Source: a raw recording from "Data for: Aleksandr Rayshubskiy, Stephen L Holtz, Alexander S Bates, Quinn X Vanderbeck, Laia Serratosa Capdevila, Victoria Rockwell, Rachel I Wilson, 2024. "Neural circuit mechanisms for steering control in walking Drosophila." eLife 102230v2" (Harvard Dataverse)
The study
The paper concerns neural circuits for steering in walking Drosophila. This deposit holds 177 volumetric two-photon trials of the central complex, from four experimental flies (17, 19, 22, 23) and four control flies.

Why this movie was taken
It is one trial (experimental fly 17, trial 30) of that collection, apparently made to perturb the compass system. Inferred from file labels: GCaMP6f in E-PG neurons, the ATP-gated channel P2X2 in P-EN1 neurons, fly tethered on a ball; controls lack the P-EN1 driver. Top: green is channel 1 (inferred GCaMP6f), magenta the red detector (source unknown). Bottom: green dF/F of the same field, black-red-yellow-white for 0 to 2.6, baseline each pixel's 20th percentile. 250 frames, 0.2421 s each, 0 to 60.5 s. Inferred puffs at 3.5, 16.5, 27.9 and 48.2 s; substance (presumably ATP), dose and site not recorded. Each frame averages 3 volumes of 16 planes, so depths overlap. Smoothed, no motion correction: brain movement can change dF/F, and dim areas may show noise. Neuropil not named (possibly ellipsoid body, oblique); orientation and scale unknown. Walking not shown.

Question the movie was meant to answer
Does the green signal change over the trial, where, and does any change relate in time to the puffs?

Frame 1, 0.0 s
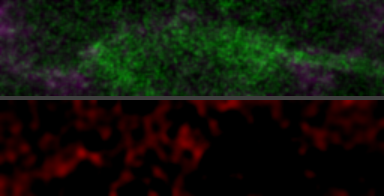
E-PG neurons form the fly's compass. From other work, each one covers a wedge of the ellipsoid body and sends an axon to the protocerebral bridge and the gall (PMC5440168), and local excitation with broad inhibition keeps one bump of activity that tracks heading. P-EN1 neurons receive E-PG input in the bridge, add turning signals, and project back to the ellipsoid body shifted by about one wedge, so they push the bump round as the fly turns. If P-EN1 cells here carry P2X2, puffed ATP should open this cation channel and depolarise them, and the E-PG calcium would report whether the bump is moved or re-seated.

At 0.0 s, before any inferred puff, the E-PG neurites show no clear bump. GCaMP6f outlines a broad arch of neuropil, possibly the ellipsoid body seen obliquely, with a tapering process leaving one flank that may be a bundle of E-PG axons. The arch is brightest near that process, yet dF/F there is at or below baseline, so the brightness probably reflects dense neurites or indicator rather than raised activity. Because baseline is the 20th percentile, this sector must be brighter for most of the trial, through activity or movement. Weak, patchy dF/F toward the middle and opposite flank may be modest activity, but similar patches in dim surroundings suggest noise.

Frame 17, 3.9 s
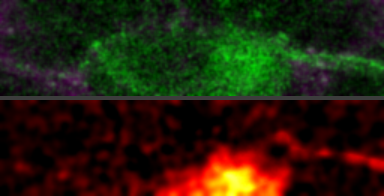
E-PG activity travels weakly round the arch before the first puff, then jumps to the process-side sector. A faint bump lights the outer arch near the process at 1.0 to 1.5 s, reaches the middle by 1.7 s, and lies over the opposite flank from 1.9 to 3.4 s, where calcium is only about 0.2 above baseline but rises together across the whole flank. The process-side sector meanwhile drops below baseline. The compass was probably following a turn, so it could carry its bump on the far flank.

By 3.6 s, within about 0.25 s of the inferred puff, E-PG neurites on the process side begin to brighten at the field edge, and they reach a dF/F of about 2 by 3.9 s as the opposite flank sinks back. If ATP opened P2X2, depolarised P-EN1 neurons probably excited the E-PG cells of this sector, since activating P-EN cells raises E-PG calcium in other work (PMC5440168), while ring-wide inhibition may have removed the weak bump. One puff cannot prove this, and a spontaneous jump remains possible.

The arch stays in place, so movement is unlikely to explain the rise. A single strand within the process brightens too, probably E-PG axons from this sector. Activity reaches the field edge, so its peak may lie outside it.

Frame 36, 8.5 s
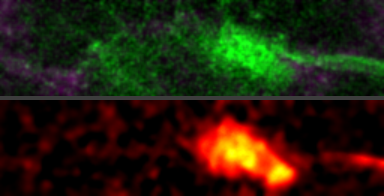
E-PG activity stays strong only briefly after the puff, shrinks to a weak remnant at the field edge, and then moves inward along the arch as it regains strength. Calcium reaches a dF/F of 2.6 or more from 4.1 to 4.6 s, is roughly halved by 4.9 s and is weak by 5.3 s, fast but plausible for GCaMP6f once firing stops. The remnant flickers at the field edge until 7.0 s, perhaps because the bump is low in amplitude or mostly in wedges outside the field.

This edge activity grows again by 7.5 s (dF/F about 1), shifts toward the process base at 7.8 to 8.0 s and becomes a compact bump by 8.5 s (dF/F about 1.8), while the opposite flank stays quiet. With no puff since 3.5 s, the shift is probably generated by the compass network, perhaps during a turn. It starts from the sector that the puff activated, so it neither confirms nor weakens a puff effect on the first rise.

One strand of the process more than doubles in brightness around 4.1 to 4.6 s while the rest of the bundle is unchanged, so the process looks thinner because a subset of E-PG axons is active, not because it moved. By 8.3 s the active strand is a neighbouring one, as expected if axons from adjacent wedges run side by side.

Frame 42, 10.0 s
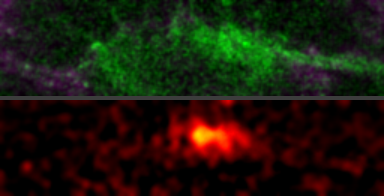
The E-PG bump is moving round the arch, from the process-side flank toward the middle, and weakening as it goes. E-PG neurites nearest the process lose calcium first, largely by 9.7 s, while those nearer the middle stay active and form the peak by 10.0 s, so the bump is not simply fading in place. The arch's outline hardly shifts, so displacement alone is unlikely to explain this. With no puff since 3.5 s, the fly may be turning, with unequal P-EN input pushing the bump while inhibition silences wedges behind it. The smaller, dimmer bump may mean weaker drive, or activity leaving the imaged depths.

A thin neurite joining the arch's outer edge brightens from 8.7 s, peaks near 9.2 s with the bump beside it, and has almost gone by 10.0 s, as the peak passes. It probably belongs to E-PG cells briefly recruited there. Within the process, the remaining signal moves to the far side of the bundle by 9.0 to 9.5 s and fades as the neighbouring sector quietens. This fits E-PG axons that lie in the bundle in the order of their wedges.

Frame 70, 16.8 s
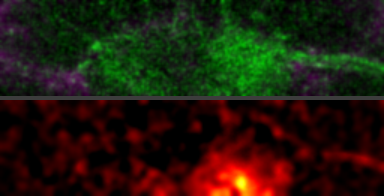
E-PG activity has appeared abruptly in the process-side sector at the field edge, about 0.3 s after the second inferred puff and near the site that rose after the first. The previous bump, weakening at 15.6 s, had already sunk close to baseline by 16.3 s, before the puff, so its loss cannot be put down to puff-driven inhibition. The repeat strengthens the case for a puff effect: P2X2-driven P-EN1 neurons may excite one set of E-PG wedges. A spontaneous jump remains possible.

Before the puff, the bump faded toward the middle by 11.2 s, showed a faint return nearer the process at 11.7 to 11.9 s, and was almost gone at 12.1 s. It re-formed nearer the process at 13.1 to 13.4 s, peaked further round at 14.3 to 14.8 s (dF/F near 2), then weakened. The second sweep did not begin at the field edge, so the bump may have drifted back and re-formed rather than circled through unseen wedges.

A strand within the process starts to brighten again with the field-edge sector, as at 3.9 s. The arch stays in place, which favours calcium in E-PG axons from that sector over tissue movement.

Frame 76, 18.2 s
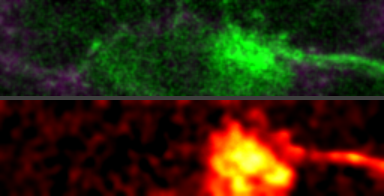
The puff-timed E-PG bump grows, holds for about half a second, then moves round the arch without the near-collapse that followed the first puff. E-PG calcium at the field edge passes a dF/F of 2.6 by 17.3 s and stays high until 17.7 s, while the opposite flank remains quiet. It then weakens at 18.0 s as activity spreads outward, and by 18.2 s the peak sits near the base of the process, about where the bump re-formed at 8.5 s. Probably the P2X2-driven P-EN1 input holds the bump briefly, then wanes as ATP clears, freeing turning signals or the network's own dynamics to move it. A spontaneous turn remains possible.

Calcium also rises along one strand of the process and in beaded neurites joining it, strongest near 17.7 to 18.0 s and still raised at 18.2 s. The strand at least doubles in brightness while its neighbours in the bundle keep theirs, so the thin look of the process marks which E-PG axons are active rather than a push on the tissue. The shift of the bump is therefore unlikely to be exaggerated by movement.

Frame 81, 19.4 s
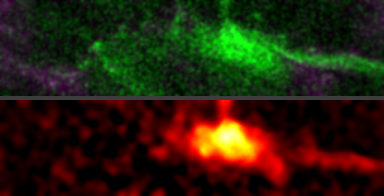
The E-PG bump keeps travelling round the arch, from the base of the process toward the middle, and this time stays strong. Neurites at the field edge lose most of their calcium between 18.2 and 18.7 s. Those on the outer side hold a dF/F above 2, and the peak then creeps further until 19.4 s. Activity is being passed between neighbouring wedges, probably by P-EN turning input or recovery from the puff, with inhibition quieting the wedges behind. The direction matches the sweep after 8.5 s, so the movement itself need not be puff-driven.

The thin neurite on the arch's outer edge brightens from about 18.7 s and is clear by 19.2 s, as the bump reaches it, while calcium in the process declines. It did the same near 9.2 s, which strengthens the idea that it carries E-PG fibres from that sector. Within the process, the active strand moves across the bundle as the bump moves along the arch, again as if axons from neighbouring wedges run in order. The process looks broader only because the strand serving the field edge has dimmed.

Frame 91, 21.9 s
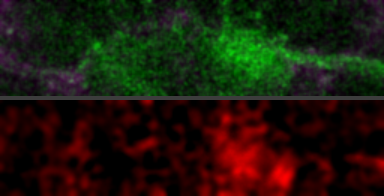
The E-PG bump holds, then loses strength and drifts back the way it came. Until 20.2 s its calcium stays high (dF/F roughly 1.5 to 2) and spreads slightly further toward the middle. By 20.7 s it has dropped sharply. The remaining activity then shifts back toward the base of the process by 21.1 to 21.4 s, and at 21.9 s only a weak, diffuse rise is left there. The opposite flank never takes over, so the bump has not visibly jumped within the field.

The reversal, more than 4 s after the puff, probably reflects a change in the balance of P-EN turning input, perhaps the fly turning back or a weakened bump wandering. The fading could mean lower excitation or activity leaving for unseen wedges. The thin outer neurite loses its signal by 20.7 s, returns faintly at 21.1 s and fades again, further linking it to this sector.

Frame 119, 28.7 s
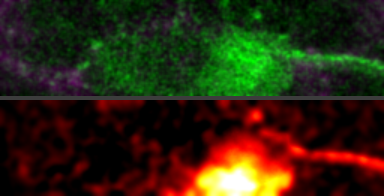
A third abrupt rise puts E-PG activity in the process-side sector at the field edge, where it arose after both earlier puffs. At 27.5 s the old bump is weak and lies further round, toward the middle, and by 27.9 s, as the inferred puff is given, it has nearly faded. E-PG calcium at the edge is up by 28.2 s and exceeds a dF/F of 2.6 by 28.7 s. Three arrivals at one place from different starting states suggest that P2X2-driven P-EN1 input excites a fixed set of wedges. Inhibition may clear what remains elsewhere, but the old bump was fading before the puff.

Between puffs, the bump recovered on the outer arch near the process base by 23.1 s, dipped at about 24.5 to 25.3 s, then peaked strongly further round at 26.0 s (dF/F about 2.2), when the thin outer neurite lit again. Such drift fits ordinary compass activity.

One strand of the process is again bright while the others are unchanged and the surrounding tissue has not moved. That fits E-PG axons from the active wedges, not a push from the puff. A direct effect of ATP without P-EN1 cells needs driverless controls: in one such trial (fly 04), nine pulses brought no consistent rise at any site.

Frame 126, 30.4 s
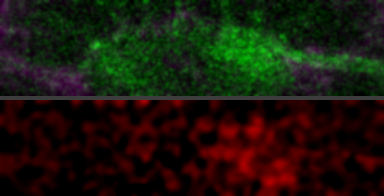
The puff-timed E-PG bump holds at the field edge for about half a second, then loses strength as its remnant shifts toward the base of the process and dims further. E-PG calcium is still at or above a dF/F of 2.6 at 28.9 s, starts to fall at 29.2 s, and drops to roughly half by 29.4 to 29.6 s, which is fast enough to suggest firing fell sharply. Activity survives nearer the process base until 30.1 s (dF/F about 1), and only a faint, diffuse rise remains there at 30.4 s.

The shift resembles that after the second puff, but the fading is closer to the first. So the puff may fix where E-PG activity starts, while its fate as ATP clears probably depends on turning input and network state. The opposite flank stays quiet, though the bump could have entered unseen wedges.

Signal in the active strand of the process peaks at 28.9 s and fades with the bump, and a beaded neurite joining it follows. The neighbouring strands stay steady throughout, so the process regains its broad look because these axons fall quiet, not because tissue relaxes.

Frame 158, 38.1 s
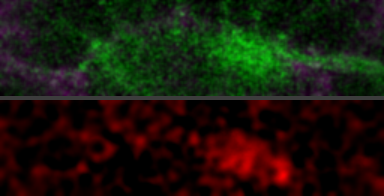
E-PG activity recovers without a puff, staying much weaker than the puff-timed bump and wandering in both directions. A weak bump is back near the process base at 30.6 to 30.9 s and then retreats to the process-side field edge, where it persists from 31.3 to 32.8 s (dF/F about 1 at most) while neurites further out are near baseline. It spreads outward again by 33.3 s and extends from the process base along the outer arch from 34.7 s. It is strongest at about 36.4 s, almost vanishes at 37.2 to 37.7 s, and returns faintly near the process base by 38.1 s.

The network is probably rebuilding a bump and shifting it with P-EN turning input, with inhibition keeping the opposite flank quiet. The breadth could reflect weak competition between wedges, or depths blended by averaging. The arch and process hardly shift, so displacement is a poor explanation.

E-PG cells can therefore return to the field-edge site without a puff, but the sector rises there only to about a fifth of its puff-timed level. The case for a puff effect rests on timing, abruptness and strength more than on location.

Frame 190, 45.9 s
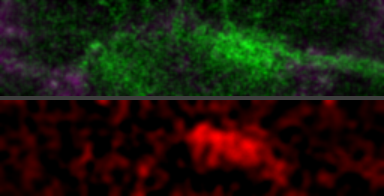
E-PG activity twice disappears from the imaged sector and returns, with no inferred puff since 27.9 s. The E-PG neurites are near baseline from 38.9 to 40.4 s and regain a broad bump on the outer arch by 40.8 s. It is strongest at 41.1 s (dF/F roughly 1.5) and its peak moves nearer the middle by 42.0 to 42.3 s. It is weaker and slightly closer to the process by 43.2 s, gone from 43.7 to 45.4 s, and back as a broad bump at 45.9 s. GCaMP6f brightness follows this cycle while the arch and process hardly shift, so displacement is a poor explanation.

A compass bump should persist, so it has probably swung into unseen wedges as P-EN input turned it back and forth, or dropped in amplitude and re-formed. The opposite flank shows no clear bump, with at most a hint of a rise during the second gap. A thin outer neurite near the middle brightens near 42.0 s as the peak arrives, consistent with E-PG fibres serving that sector.

Near-complete loss without a puff means that fading after a puff is not by itself a sign of ATP clearing.

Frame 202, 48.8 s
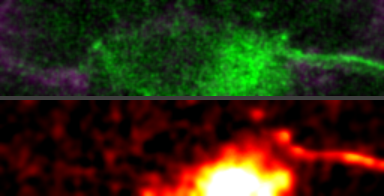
E-PG activity rises in the process-side sector at the field edge for the fourth time in four inferred puffs, which makes coincidence with spontaneous turns less likely. Before the puff, the E-PG bump brightens on the outer arch nearer the middle at 46.4 to 46.7 s (dF/F near 2), weakens by 47.4 to 47.6 s and partly recovers by 47.9 s. At 48.1 s, just before the puff, it is already weakening and spreading back toward the process base. At 48.4 s, as the puff is given, only diffuse activity spans the old site and the edge. By 48.8 s E-PG calcium exceeds 2.6 over a broad area at the edge, while the old site and opposite flank are quiet.

The old bump was fading and moving before the puff, so early puff-driven inhibition is not needed to explain its loss. P2X2-driven P-EN1 neurons probably excite the edge wedges directly, and the large new bump may suppress what is left elsewhere.

One strand of the process lights from 48.6 s with the edge sector, followed by the beaded neurites. The rest of the bundle keeps its brightness, so these are probably E-PG axons of the active wedges rather than displaced tissue.

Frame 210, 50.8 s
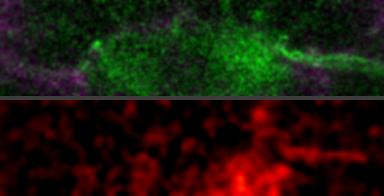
The fourth puff-timed E-PG bump strengthens, holds, then fades almost where it formed. E-PG calcium spreads to its widest at 49.3 s, the largest response of the four, and stays above a dF/F of 2.6 over much of the sector until 49.6 s, a somewhat longer plateau than before. It shrinks at 49.8 s and shifts only slightly inward from the field edge by 50.1 s. It then falls to roughly half its former strength by 50.3 to 50.5 s, leaving weak activity by 50.8 s. P2X2-driven P-EN1 input probably wanes as ATP clears or the channels desensitise, and no wedge in view takes over strongly. Very weak signal on the opposite flank at 50.8 s is near noise.

The beaded neurites and the active strand of the process peak at about 49.3 s, together with the neuropil, and fade with it. Other strands in the bundle stay steady, so this is probably calcium in E-PG axons of the same wedges. The process regains its broad look as these axons dim, with no sign that tissue was pushed or relaxed.

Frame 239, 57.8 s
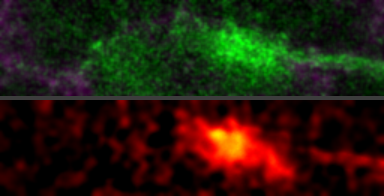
E-PG activity comes and goes twice more without a puff, so the compass network can still rebuild a bump after the fourth perturbation. Only a faint trace of the puff-timed activity is left at the field edge by 52.0 s. A moderate bump (dF/F about 1) is back near the process by 53.2 s and lies slightly further out on the arch at 54.4 s. E-PG calcium is near baseline from 55.4 to 56.6 s, then returns by 57.8 s as a compact bump between the process base and the middle, with a dF/F of about 1.6, almost 10 s after the puff.

P-EN turning input has probably swung the bump out of view and back, but a collapse and re-formation remains possible. A faint patch near the arch's top at 55.4 s might mark its exit, though it is close to noise. GCaMP6f follows the same cycle while the arch barely shifts, so displacement is a poor explanation.

This bump is strong but below the puff-timed peaks and away from the edge, so any puff effect on position appears transient.

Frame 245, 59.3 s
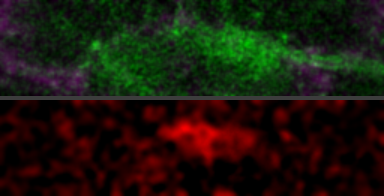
The E-PG bump strengthens briefly, then loses most of its calcium nearly in place before a weak remnant appears nearer the middle of the arch. It is strongest at 58.1 s (dF/F near 1.9). It falls to roughly half by 58.8 s and is a faint, spread-out rise by 59.0 s. At 59.3 s the remnant (below about 1) lies toward the arch's top, while the process-base side has quietened and the opposite flank shows no clear bump.

Because the fading precedes the shift, excitation probably weakened first, perhaps with less P-EN drive, and the weakened bump then drifted. A bump leaving for unseen wedges would look similar. The decline is slow enough to include GCaMP6f's own decay.

Axonal signal in the process fades from about 58.6 s, along with the neuropil, while the arch is steady, so displacement is a poor explanation. More than 10 s after the last puff, this is probably ordinary compass dynamics.

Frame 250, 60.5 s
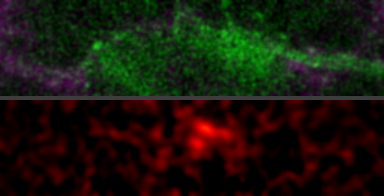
The E-PG network ends the trial with a weak, unsteady bump on the arch between the outer arch and its top, more than 12 s after the last inferred puff. E-PG calcium recovers slightly at 59.5 s (dF/F about 1), sinks by 60.0 s, and returns as a small patch at 60.5 s. These changes are close to frame-to-frame flicker, so they show low E-PG activity rather than a clear collapse and rebirth. The opposite flank shows no clear bump, and the arch and process stay put. The weak peak stays near the place it had reached by 59.3 s and travels no further.

Across the trial, E-PG activity waxes and shifts without puffs, but all four puffs are followed within a second by an abrupt, strong rise at the same process-side edge. That fits transient P2X2-driven P-EN1 input, though matched driverless controls and walking data are needed to confirm it.

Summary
E-PG neurons encode heading as a bump of activity, shaped by local excitation and broad inhibition. From other work, P-EN neurons shift this bump when the fly turns. Here, E-PG calcium showed no clear bump at 0.0 s, then a weak bump swept from the outer arch (1.2 s) over the middle to the opposite flank (1.9 to 3.4 s). Calcium rose sharply in the process-side sector at the field edge by 3.9, 16.8, 28.7 and 48.8 s, shortly after each inferred puff. P2X2-driven P-EN1 neurons probably excited these wedges. Before the last three puffs the old bump was already fading, so the movie does not show that the puff silenced it.

The high activity lasted only about a second, and its fate varied. It shrank to a weak remnant after the first puff, moved round the arch after the second (18.2 to 19.4 s), and faded with little travel after the third and fourth. Between puffs the bump re-formed, drifted, reversed (20.2 to 21.9 s) and repeatedly faded, for example at 39.4 and 44.7 s. It recovered strongly by 58.1 s, but was weak at 60.5 s. The opposite flank carried only the weak bump before the first puff.

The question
Partly answered. E-PG calcium clearly changes, mainly between the process-side field edge and the middle of the arch. The frames at 16.8, 28.7 and 48.8 s, with 3.9 s earlier, show abrupt rises at a similar site, each beginning within about half a second of an inferred puff; dF/F eventually passes about 2.6. Without a puff the same sector rose only to roughly a quarter of that level or less. The 0.0 and 60.5 s frames show weak activity for comparison.

That timing supports a puff effect. Movement is a poor explanation, because the arch and surrounding tissue stay in place and one strand of the process brightens without its neighbours losing signal. In trials from two other experimental flies (22 and 23), pulses were also followed by rises at a fixed site, whereas in one driverless control trial (fly 04) nine pulses brought only small, scattered changes. One control trial, inferred puff times, unknown dose and missing walking data still leave the cause unproven. The bump's peak may also lie outside the field.

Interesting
First, E-PG activity reaches a similar sector from different starting states. Puffed P-EN1 cells may feed fixed wedges. I am fairly confident of the pattern, less of the cause; moving the pipette along the protocerebral bridge should move the landing site.

Second, the fine neurites appear to be ordered by wedge. An outer neurite brightens as the bump passes the outer arch (9.2, 19.4, 26.0, 42.0 s). Within the process, one edge strand and the beaded neurites brighten with the field-edge bump (4.4, 17.7, 28.9, 49.3 s), a more central strand with the process base, and a strand on the far side with the outer arch. The process is probably a bundle of E-PG axons, and its apparent thinning after puffs shows which axons are active. I am fairly sure of the order, less of the target, which could be the gall; single-cell labelling would test this.

Third, the bump nearly disappears from view without puffs (39.4, 44.7, 55.4 to 56.6 s). It may enter unseen wedges or lose amplitude. I am confident of the fading but unsure why; imaging the whole ring or bridge while recording turning would distinguish these.

